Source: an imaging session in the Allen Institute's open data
# Somatostatin cells that differ over pictures and unite over a film

For an hour, twenty inhibitory neurons in a mouse's primary visual cortex responded to flashed photographs, mostly weakly and each with its own favourites. Then a film began, the mouse started to run, and most of the cells became far more active than at any time in that hour. Thirteen cells that had little in common in their taste for pictures now shared two great bursts. The larger came about 21 seconds into the 30-second film, and it came in full only on the seven showings when the mouse was running at that moment.

The pictures had given a hint of which cells would respond most. The few whose responses grew when a picture was repeated were among the strongest in the film. Those that faded were mostly weak in it.

## The cells and the experiment

Somatostatin (Sst) cells are one of the main classes of cortical inhibitory neuron, and many of them inhibit the dendrites of excitatory pyramidal cells. Other work has established three things that matter here. Sst cells in the upper layers pool excitation from pyramidal cells over a wide stretch of cortex (Adesnik and colleagues, 2012). The synapses that excite them facilitate, growing stronger during a train of spikes, so that their inhibition arrives with a delay (Stachniak and colleagues, 2023). And they exchange inhibition with VIP cells, another inhibitory class, whose activity rises with running (Millman and colleagues, 2020).

The cells described here lay 275 µm deep, around lower layer 2/3, in a five-month-old female mouse of the Allen Institute's Visual Behavior project. They carried the calcium indicator GCaMP6f and were imaged 31 times a second with a two-photon microscope. Activity is given as ΔF/F, the percentage rise in a cell's fluorescence above rest. It grows with firing, but not in proportion.

The mouse had been trained to lick for water when a repeated picture changed. On this day it only watched, with the spout withdrawn and a disc to run on. The eight pictures were fairly new to it: they were not its training set, and it had met them in three earlier sessions. A picture appeared for a quarter of a second every three quarters of a second. It changed 355 times in the hour, and 192 flashes were left out. Five minutes of grey screen came before and after, and the session ended with ten showings of the film.

## The film reveals a range that the pictures seldom use

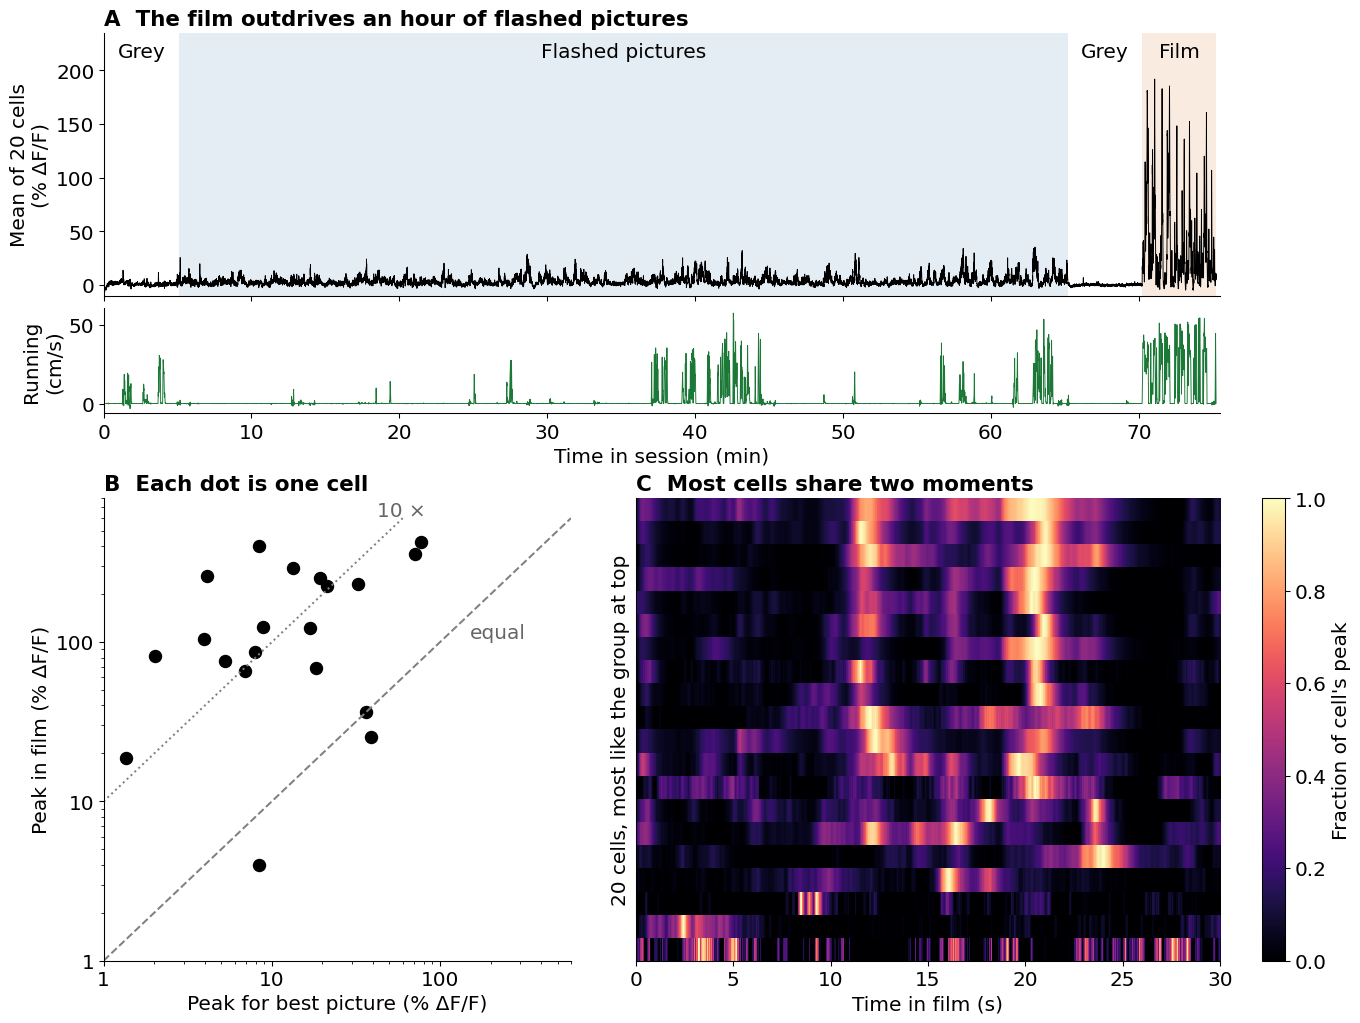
The cells averaged 3.7% ΔF/F above their grey-screen level during the pictures and 32% during the film, nearly nine times as much (panel A). Averaged over repeats, the median cell peaked at 11% for its best picture and at 114% in the film (panel B). One cell that peaked at 4% for its best picture reached 260% in the film. Single moments differed less: the median cell's largest event was about 110% in the picture hour and 240% in the film. Yet for almost a quarter of the film, the population stayed above the highest level it had reached in that whole hour. The signal belonged to the cell bodies, since removing all of the surrounding tissue's glow left the ninefold difference intact.

Part of the difference came from the animal's state. The mouse ran for 8% of the picture hour and 57% of the film, and its pupil was about half as wide again during the film. With the mouse running in both cases, the film's advantage was 6.8-fold, and with the mouse still it was 4.2-fold. With the mouse still and the pupil equally wide, it shrank to 2.2-fold. That remainder could reflect time on screen, because the pictures were shown only a third of the time. Even in a standing mouse, however, one moment of the film drove the population above 100%, more than twice its highest level during the pictures. The largest signals arose when the film and an aroused, moving animal came together.

Three cells went the other way and were less active during the film than during the pictures. Two of them were among the four strongest responders to pictures. The film therefore changed which cells were active as well as how active they were.

One possible mechanism is that a continuous moving scene keeps pyramidal cells firing long enough for their synapses onto Sst cells to facilitate, whereas a brief flash cuts the process short. Motion or other content must matter too, since parts of the film did almost nothing. The indicator probably exaggerates the contrast, because it brightens disproportionately during sustained firing. A ninefold signal need not mean nine times as many spikes.

## Thirteen cells share the same moments

The film drove the population in two main bursts, at about 12 and 21 seconds (panel C above). The second and larger one lasted 2.7 seconds at half height. Between 25 and 28 seconds, with the film still playing, activity fell almost to the grey-screen level. Each cell's time course was highly repeatable, with a median correlation of about 0.94 between the averages of odd and even showings.

Thirteen cells followed this common pattern. Their film responses correlated at 0.63 on average, and at 0.60 in showings that played no part in picking out the group. Yet their picture preferences correlated at only 0.10, and each of the eight pictures was the favourite of at least one of them. Picking the group by the film flatters this contrast: the thirteen cells most alike in picture preference correlated at 0.41 for the pictures and 0.33 for the film.

The unity came largely from the two bursts, outside which the group's correlation was 0.34. Most of the other seven cells had moments of their own, near 2, 9, 16, 18 or 24 seconds. Across all twenty the contrast was therefore slight, 0.30 for the film against 0.14 for picture preferences, or 0.24 when the rise and fall of each picture response is included.

The members of the group did not switch on at the same instant. In the main burst the earliest reached half height at 19.0 seconds and the latest at 20.5 seconds. This spread argues against a single jolt of the tissue or a flash of stray light.

A plausible reading is that brief, modest input exposes the differences between the cells' excitatory partners, while strong input across the visual field recruits their overlapping pools together. The film's frames were not available, so the visual feature behind the bursts remains unknown.

## The largest burst goes with running

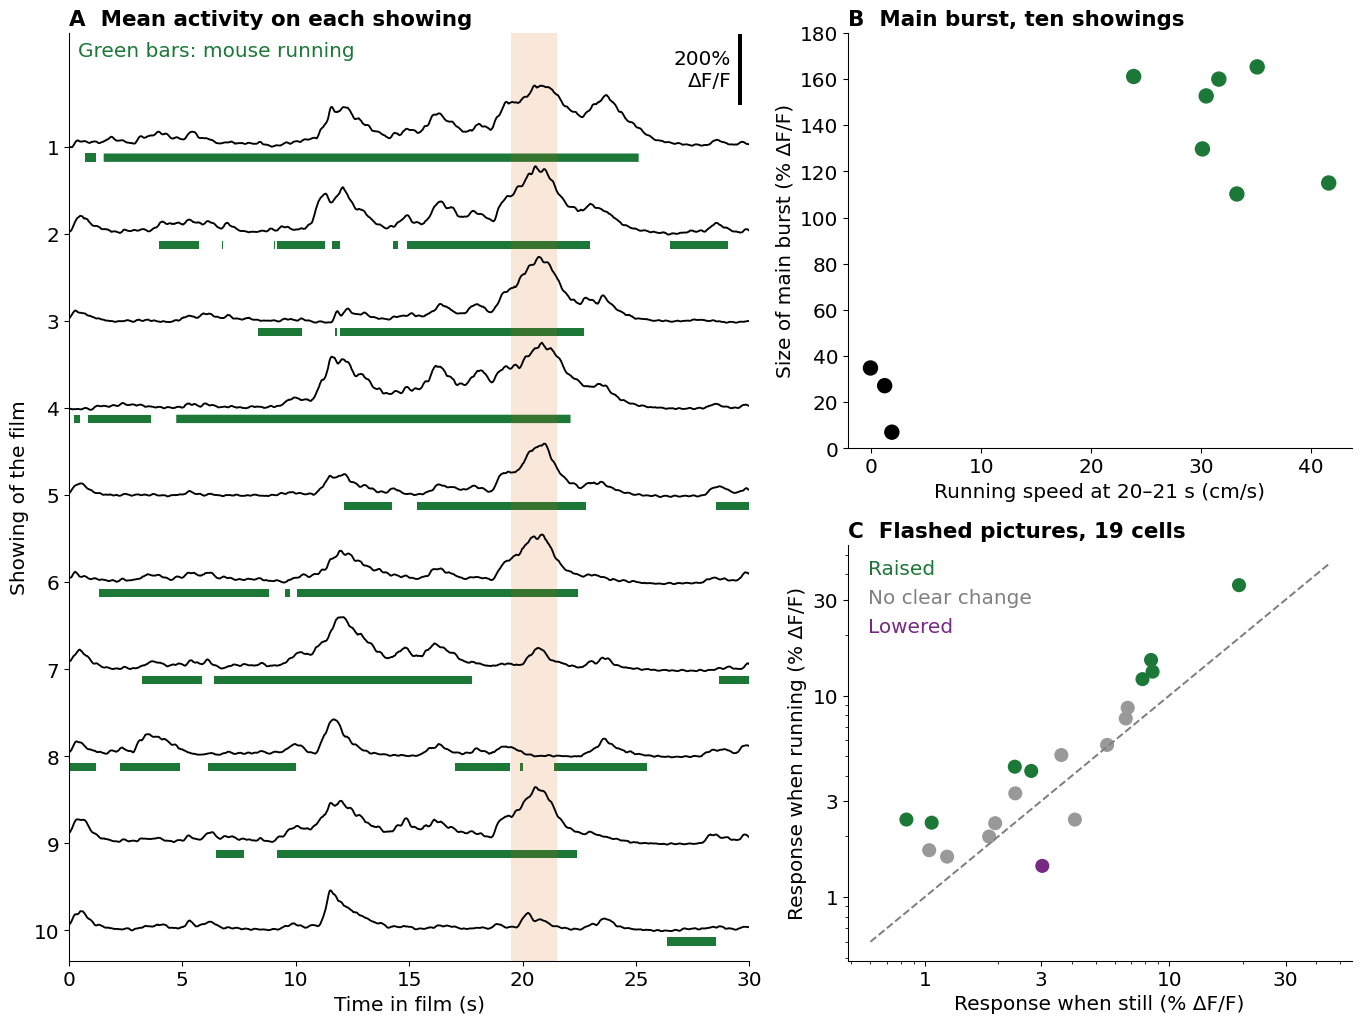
On seven showings the mouse was running at 24 to 42 cm/s when the main burst was due, and the population reached 110 to 165% ΔF/F. On the other three it had stopped or was barely moving, and the population reached only 7 to 35% (panels A and B). On average that is a sixfold difference for the same frames of film. Fatigue alone does not explain it, because the burst failed on the seventh and eighth showings, returned on the ninth, and failed again on the tenth.

Across the whole film, comparing like moments, the cells were 2.7 times as active during running as during rest. The dependence was not absolute. The burst at 12 seconds survived in a standing mouse at about 60% of its running size. The three failures of the main burst are also few, and in two of them the eye pointed outside the range measured during the full bursts. Gaze may have contributed.

Running had a smaller effect on responses to pictures, raising them by 46% overall for the same pictures at the same stage of the session. Of the 19 cells that responded to pictures, eight were clearly enhanced, by 1.5 to 2.9 times, ten showed no clear change, and one was halved (panel C). That last cell was about twice as active with running during the film, so even the sign of the effect could depend on the stimulus. Preferences largely survived, with a median correlation of 0.85 between running and rest. A wider pupil in a resting mouse added only 12%, which was within chance.

Running alone did very little. In the 37 seconds of running in front of a grey screen, mean activity did not change, although two cells rose by 5 and 12% ΔF/F. The sample is short, and Dipoppa and colleagues (2018) found that running raised most Sst cells even on a grey screen.

In this session, then, running seemed mainly to amplify visual drive. The simplest textbook circuit predicts suppression: running excites VIP cells, which silence Sst cells. Earlier studies found that this account fails during visual stimulation, when running enhances Sst responses (Pakan and colleagues, 2016; Dipoppa and colleagues, 2018). This session agrees, and shows how large the enhancement can be for a natural scene. Probably the extra excitation from pyramidal cells outweighs the extra inhibition from VIP cells.

The mouse's behaviour was itself tied to the film. After six of the seven full bursts it halted at nearly the same point, between 22.1 and 23.0 seconds. That does not show that Sst cells stopped it. The scene could have caused both events, and the mouse often ran straight through the earlier burst.

## Each cell keeps its own picture preferences

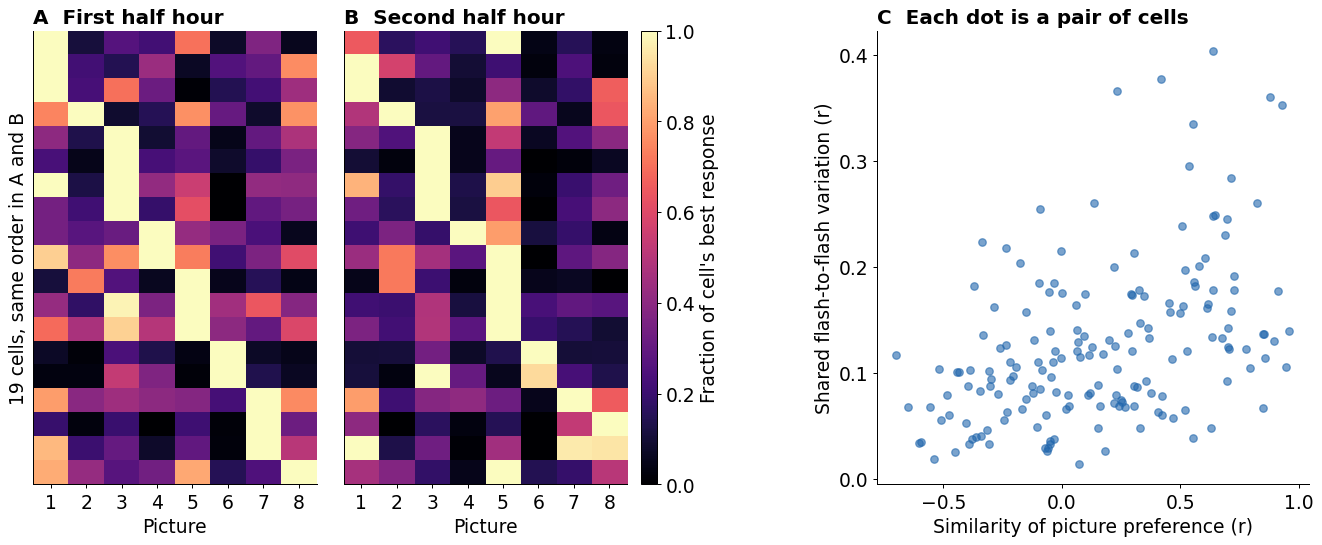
Nineteen of the twenty cells responded to the pictures beyond the glow of the surrounding tissue, and all nineteen distinguished among them. Clear responses reached half height a median of 140 ms after the picture appeared. For the median cell, only two of the eight pictures evoked more than half of its best response. The best responses, averaged over the flash and its immediate aftermath, ranged from 2% to 46% ΔF/F.

Together the cells carried a good deal of information. Their responses to a single flash identified the picture 62% of the time in held-out trials, against 12.5% by chance.

Preferences held through the hour (panels A and B). The median correlation between a cell's profile in the first and second half hours was 0.87, and 13 of the 19 cells kept the same favourite. The pattern from the first half identified 65% of flashes in the second. This stability survived a slow drift of the tissue that changed the resting brightness of individual cells by 0.7 to 1.9 times. Response size was less steady than preference. It rose by about a third in the second half, when the mouse also ran more and had a wider pupil.

Pooling many inputs evidently does not make an Sst cell indifferent to what is shown. Each probably inherits a bias from the pyramidal cells it samples and from the patch of the scene they see. One cell supports the role of position: where the eye pointed predicted about half of the variation in its response to its favourite picture. In nine other strongly responding cells, eye position predicted at most about a sixth.

## Cells with similar preferences fluctuate together

The same picture evoked different responses from one flash to the next, and the cells shared part of this variation. All 171 pairs of responsive cells were positively correlated, with a mean of 0.13. Pairs with similar preferences averaged 0.18, and pairs with opposed preferences 0.10 (panel C above). Distance mattered about as much: cells within 100 µm of each other averaged 0.17, and cells more than 250 µm apart 0.09.

Running, pupil size, gaze, tissue movement, slow drift and background glow together accounted for at least a third of the mean correlation. The remainder, 0.08, or 0.04 on a stricter allowance for the glow, still depended on both preference and distance. The most strongly coupled pair lay 150 µm apart, too far to be one cell counted twice.

Coupling also depended on what was on the screen. The 24 pairs that shared a favourite picture correlated at 0.35 on average while it was showing, and at 0.13 during the other pictures. Twenty of them were most tightly coupled during that favourite. This is what one would expect if the cells drew on a common set of pyramidal neurons, whose fluctuations reach both only when a picture activates them. Weak responses are also harder to measure, which would add to the effect.

## Repetition builds some cells up and wears others down

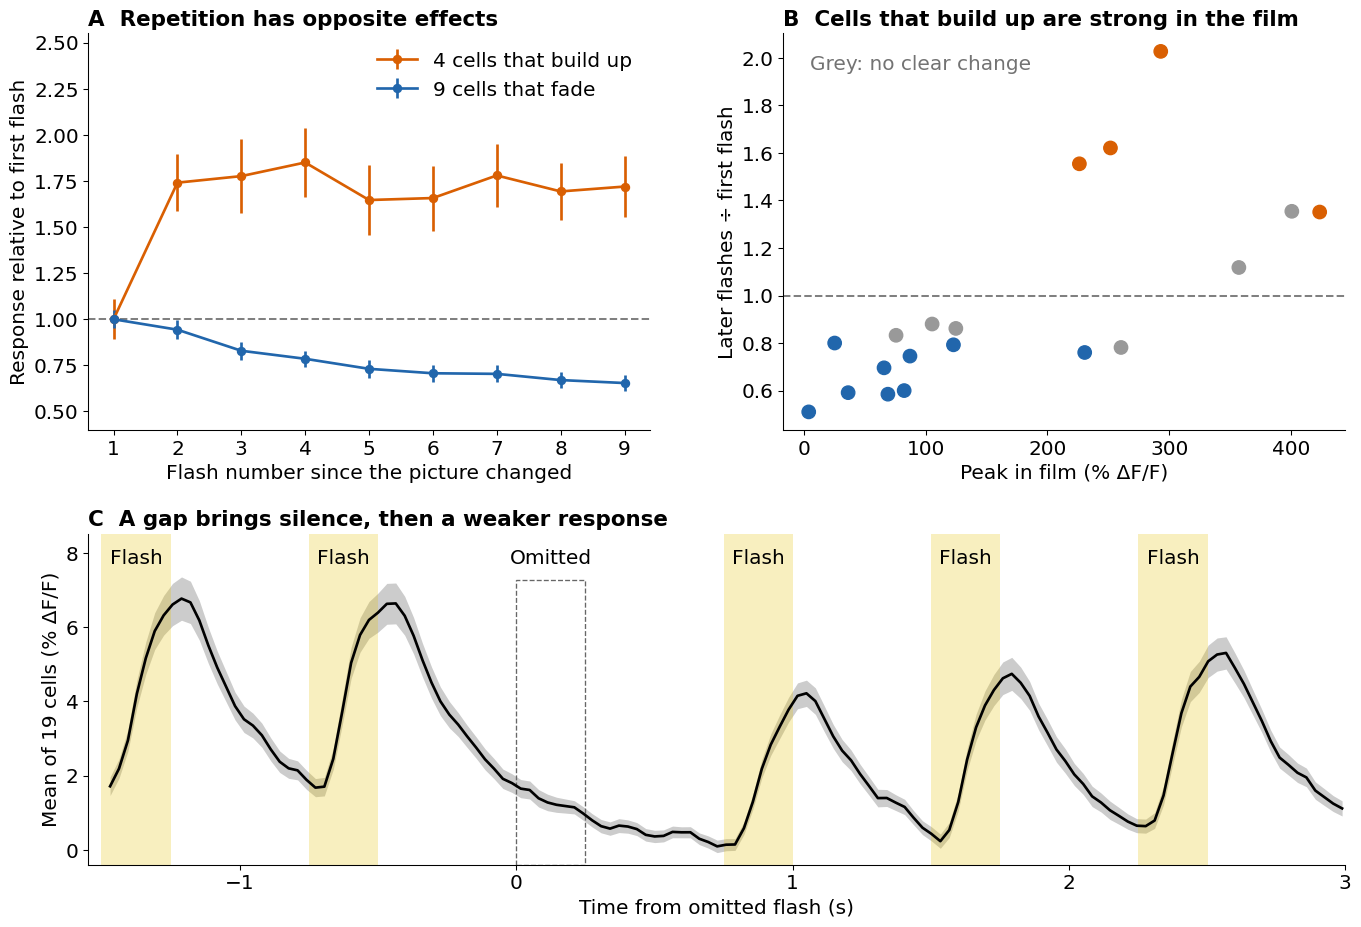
As a population, the cells made little of a change of picture, the very event the mouse had been trained to report. Their summed response to the fifth through eleventh flashes of a picture was 90% of their response to the first. The median cell fell further, to 79%, but the strongest responder grew. The near balance thus concealed two opposite behaviours (panel A).

Nine cells faded with repetition, losing 20 to 49% of their first response gradually over several seconds. Four cells built up, gaining 35 to 103%, and as a group they made most of that gain by the second flash. Six showed no clear change. The tendency was a stable trait of each cell, with a rank correlation of 0.84 between the two half hours. It persisted in the resting mouse and after allowing for fluorescence left over from the previous flash.

A cell's response to repetition predicted its response to the film (panel B). The four building cells had a median film peak of 272% ΔF/F and the nine fading cells 69%. Across the 19 cells the rank correlation was 0.74. It fell to about 0.4, at the edge of chance, after allowing for how brightly each cell stood out from its background. The link is therefore suggestive, and the cells may form a continuum and not two types.

The build-up did not seem to be a memory for one particular picture. When one of a building cell's two favourite pictures directly replaced the other, its first response was already large, 1.3 to 5.5 times the response that followed a less effective picture. This was beyond chance in three of the four cells, though each had only about a dozen such changes. Having just been driven may be enough to prime them.

Fading probably reflects adaptation in the excitatory cells that supply the drive. Building could come from facilitating synapses or from a gradual release from inhibition. It could also arise partly in the indicator, if leftover calcium makes the next spikes look brighter, and that would favour large film signals too. Heintz and colleagues (2022) found a similar division during sustained high-contrast stimulation, with 68% of Sst cells depressing and 32% sensitizing. Here 13 of 19 leaned towards fading and six towards building. In effect, a new picture and a repeated one recruit different mixtures of inhibitory cells while the total falls only modestly.

## A missing flash weakens the next response

When an expected flash was left out, none of the 19 responsive cells signalled its absence. Their activity simply decayed to rest (panel C above). A longer pause should let an adapted cell recover, yet the next flash raised fluorescence 18% less than the one before the gap, and the rise was smaller in 17 of the 19 cells. Across the same interval without a gap, the loss was only 3%. Responses were still about a tenth down on the following two flashes.

An ordinary response rides on the decaying fluorescence of the previous flash, which hides part of it. Allowing for this, the loss after a gap was about a third, and it was similar in building and fading cells, at 34% and 28%. The weakening therefore extended to cells of both kinds.

One candidate is a primed state, in the synapses or the indicator, that leaks away within a second or two unless it is renewed. Another is inhibition from VIP cells, which ramp up during omissions of familiar pictures, though much less with novel ones (Garrett and colleagues, 2020). These pictures lay between new and familiar, and no VIP cells were recorded, so the session cannot decide between the two.

The twentieth cell had almost no picture response of its own and produced rare, sharp events, a few of them during omissions. They were too few, and too confined to the second half hour, to count as an omission signal.

## What this suggests about the circuit

These are twenty cells in one mouse, found because they were active, and the film came only at the end of the session. Within those limits, the same inhibitory population worked in two ways. Under brief flashes it was weakly driven on average and selective, with stable differences between cells in what they preferred and how they responded to repetition. At certain moments of a film, above all in a running animal, most of it acted together and far more strongly.

A reasonable guess is that pyramidal dendrites receive modest, stimulus-specific inhibition in the first condition and seconds-long waves of broad inhibition in the second. Their response was not measured. What the session does show is that an Sst cell that responds only weakly through an hour of flashed pictures can be among the most active a few minutes later.

